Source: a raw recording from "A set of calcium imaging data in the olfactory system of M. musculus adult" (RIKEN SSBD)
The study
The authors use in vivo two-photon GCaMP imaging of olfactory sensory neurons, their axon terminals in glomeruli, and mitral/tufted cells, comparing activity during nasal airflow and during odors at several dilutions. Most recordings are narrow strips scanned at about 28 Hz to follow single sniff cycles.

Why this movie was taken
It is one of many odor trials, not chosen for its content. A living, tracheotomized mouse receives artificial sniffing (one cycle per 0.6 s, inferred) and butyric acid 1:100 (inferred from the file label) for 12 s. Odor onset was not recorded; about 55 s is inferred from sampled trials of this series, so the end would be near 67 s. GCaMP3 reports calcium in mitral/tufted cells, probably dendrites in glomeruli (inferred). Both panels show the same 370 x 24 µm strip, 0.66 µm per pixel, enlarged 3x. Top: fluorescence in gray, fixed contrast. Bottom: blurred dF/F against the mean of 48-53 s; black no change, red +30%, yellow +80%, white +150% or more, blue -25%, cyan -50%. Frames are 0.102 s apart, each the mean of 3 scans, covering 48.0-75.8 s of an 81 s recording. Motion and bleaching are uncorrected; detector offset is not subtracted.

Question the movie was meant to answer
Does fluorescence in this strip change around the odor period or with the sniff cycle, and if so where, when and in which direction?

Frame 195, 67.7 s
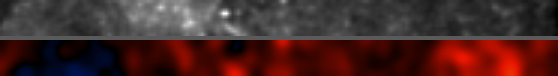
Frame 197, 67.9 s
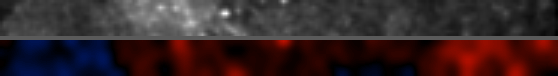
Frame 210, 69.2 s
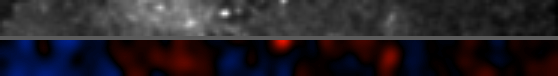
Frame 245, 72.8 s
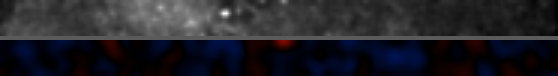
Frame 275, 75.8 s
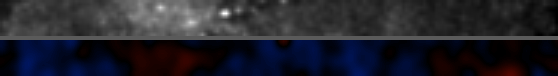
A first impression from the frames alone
A compact structure gains calcium only after odor leaves and holds it for seconds. Seen: it is little brighter than its surroundings during odor. As the neuropil empties, its raw GCaMP3 fluorescence climbs to about 60% above rest by 67.7 s, 85-90% until about 70.5 s, and is still about a third above rest at 75.8 s. The notes report the same in four trials, tied to each trial's own odor end. Known: offset-excited juxtaglomerular cells are a small minority, and some mitral and tufted cells prefer falling concentration. Inference: inhibition driven by the surrounding odor-excited tufts is lifted, giving rebound or sustained firing. Persistence for several seconds, over many sniffs without odor, is longer than a simple rebound would suggest and could carry a memory of the odor just removed. A repeatable depth shift at odor end is the main alternative.

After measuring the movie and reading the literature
A tiny bulb process lights up when odor ends
In one mouse olfactory bulb field, a structure about 1.5 µm wide inside an odor-activated area shows almost no brightening of its own when odor arrives, but in four of four trials it brightens strongly about one sniff after the odor ends and stays bright for about five seconds.

When the odor leaves, most of this strip fades to rest within one or two seconds. One small structure at the upper edge of the middle neuropil does the opposite, in four of four trials. About 1.5 µm wide, it brightens after the last odor-laden sniff and stays bright for seconds. In the movie given, its fluorescence was about 65% above rest in late odor, like its flanks, then about 150% above at 68-70.5 s and 80% above at 73-76 s, with the flanks near rest. Flank-subtracted, it rises 164-249 counts, against a resting SD of 19-24.

Odor end varied by about half a second, and the spot followed: half-rise 0.66 s after the last odor sniff, below half height at 6 s. 'Only after odor leaves' needs narrowing. There is no clear local response at odor onset, but in three of four trials the spot creeps up to 10-18% of its later amplitude before odor ends. A second, weaker interior spot behaves similarly; it beats every control window in three of four trials.

Movement is the main worry, because the spot touches the edge and its resting contrast differs between trials as the field drifts. In the soma region position does not step at odor end, and resting motion predicts -21 to +7 counts. Elsewhere vertical displacement reaches 0.13 pixel, worth perhaps 30-40 counts by inference, still far too little. The surrounding image is unchanged (r 0.96-0.99). A very local depth change remains possible without a reference dye. Averaging, smoothing and gamma cannot make a rise locked to odor end; edge padding may exaggerate its size, but the second native row rises too.

So the calcium rise is very probably real. Its cause is untested. A mitral or tufted dendrite is likely if expression is restricted as inferred. Release from inhibition is plausible, yet net suppression during odor appears slightly in only one of four trials. With one odor duration, a slow or delayed ON response is not formally separated from OFF. Memory has no support.

OFF responses are known: 3% of responding juxtaglomerular cells, where latency followed stimulus duration; occasional mitral cells, with none in nearly 1000 external tufted pairs; and mitral/tufted cells preferring concentration decreases. What remains new is modest: one neurite-sized element, in one animal and odor, with a tail of about five seconds beside excited processes. The source paper could not be opened, so its plots are unchecked.

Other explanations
1. Local depth or lateral shift at odor end bringing a bright object into the strip edge (about 0.10). For: edge location, resting bright object, odor-linked x drift, position sensitivity between trials. Against: no step in soma-region position, expected effect about 30-40 counts at most in plane, stable post-odor image, latency following each trial. The second spot's different time course argues against one rigid shift, but that spot is weaker evidence. A very local z change is not excluded.

2. Unmasking of a constant process as neuropil empties, or spill/slow indicator decay (about 0.03 together). Against: raw counts rise as the surround falls.

3. Blood-flow change (about 0.05). For: seconds-long scale. Against: over 100% local rise in about 1.5 µm while flanks return to rest.

4. Delayed ON response about 12 s after onset. Not separable here: onsets (55.4-55.8 s) and ends jitter together. The rise one sniff after the signal falls favours OFF; the slow creep in 3 of 4 trials leaves room for a slowly building component.

5. Interneuron or other process rather than mitral/tufted (about 0.2 on identity): the expression line is inferred. Does not change the OFF finding.

6. Processing: averaging of 3 scans, smoothing, gamma and compression act identically in time, so they cannot create a rise locked to odor end; smoothing with edge padding may inflate its size at row 0, but the second native row shows it too.

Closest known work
Nearest: PMC3578271 (opened): two-photon imaging in mouse bulb; juxtaglomerular OFF cells, 3% of responders, and 2% of glomerular regions, with latency shown to follow stimulus duration; 4 of 7 odor-inhibited cells fired above prestimulus rate after odor. Same: calcium rise at odor end. Differs: somata and glomerular regions, synthetic dyes, typically 2 s odors. Left as new: one neurite-sized element, 12 s odor under artificial sniffing, a tail of about 5 s.

PMC4219419 (opened): mitral cells occasionally show off responses, rarely glomerular interneurons, none in almost 1000 external-tufted-cell odor pairs. Same kind; differs: passages read concern cells, not single neurites.

PMC6397952 (opened): a subset of M/T cells responds to concentration decrements. Differs: spiking per sniff; no seconds-long calcium tail in passages read.

PMC8059884 (opened): glutamate onto M/T dendrites can decline slowly after offset. Differs: prolonged ON.

PMC3610170 (opened): offset sniff bursts can give apparent responses in awake mice; here sniffing is artificial (inferred).

PMC3761593 (odor afterimage): could not be opened; title only, from a reference list.

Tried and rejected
Rigid motion and plane change; neuropil contamination, fitted flank scales 0.69-0.97; saturation, about 0.03% of gray-panel values; chance patch, edge and interior controls; edge-row effect, second native row also rises. Not claimed: sniff locking of the OFF signal (1.64 Hz power raised in 2 of 4 trials); suppression during odor (1 of 4 trials for the main spot). The second spot dips 27-51 counts below its flanks at 56-58 s in 4 of 4 trials, but its raw signal rises then, so the dip may be over-subtraction of brighter flanks. A one-frame-scale jump in position near 70 s in trial 13 does not coincide with the spot's start.

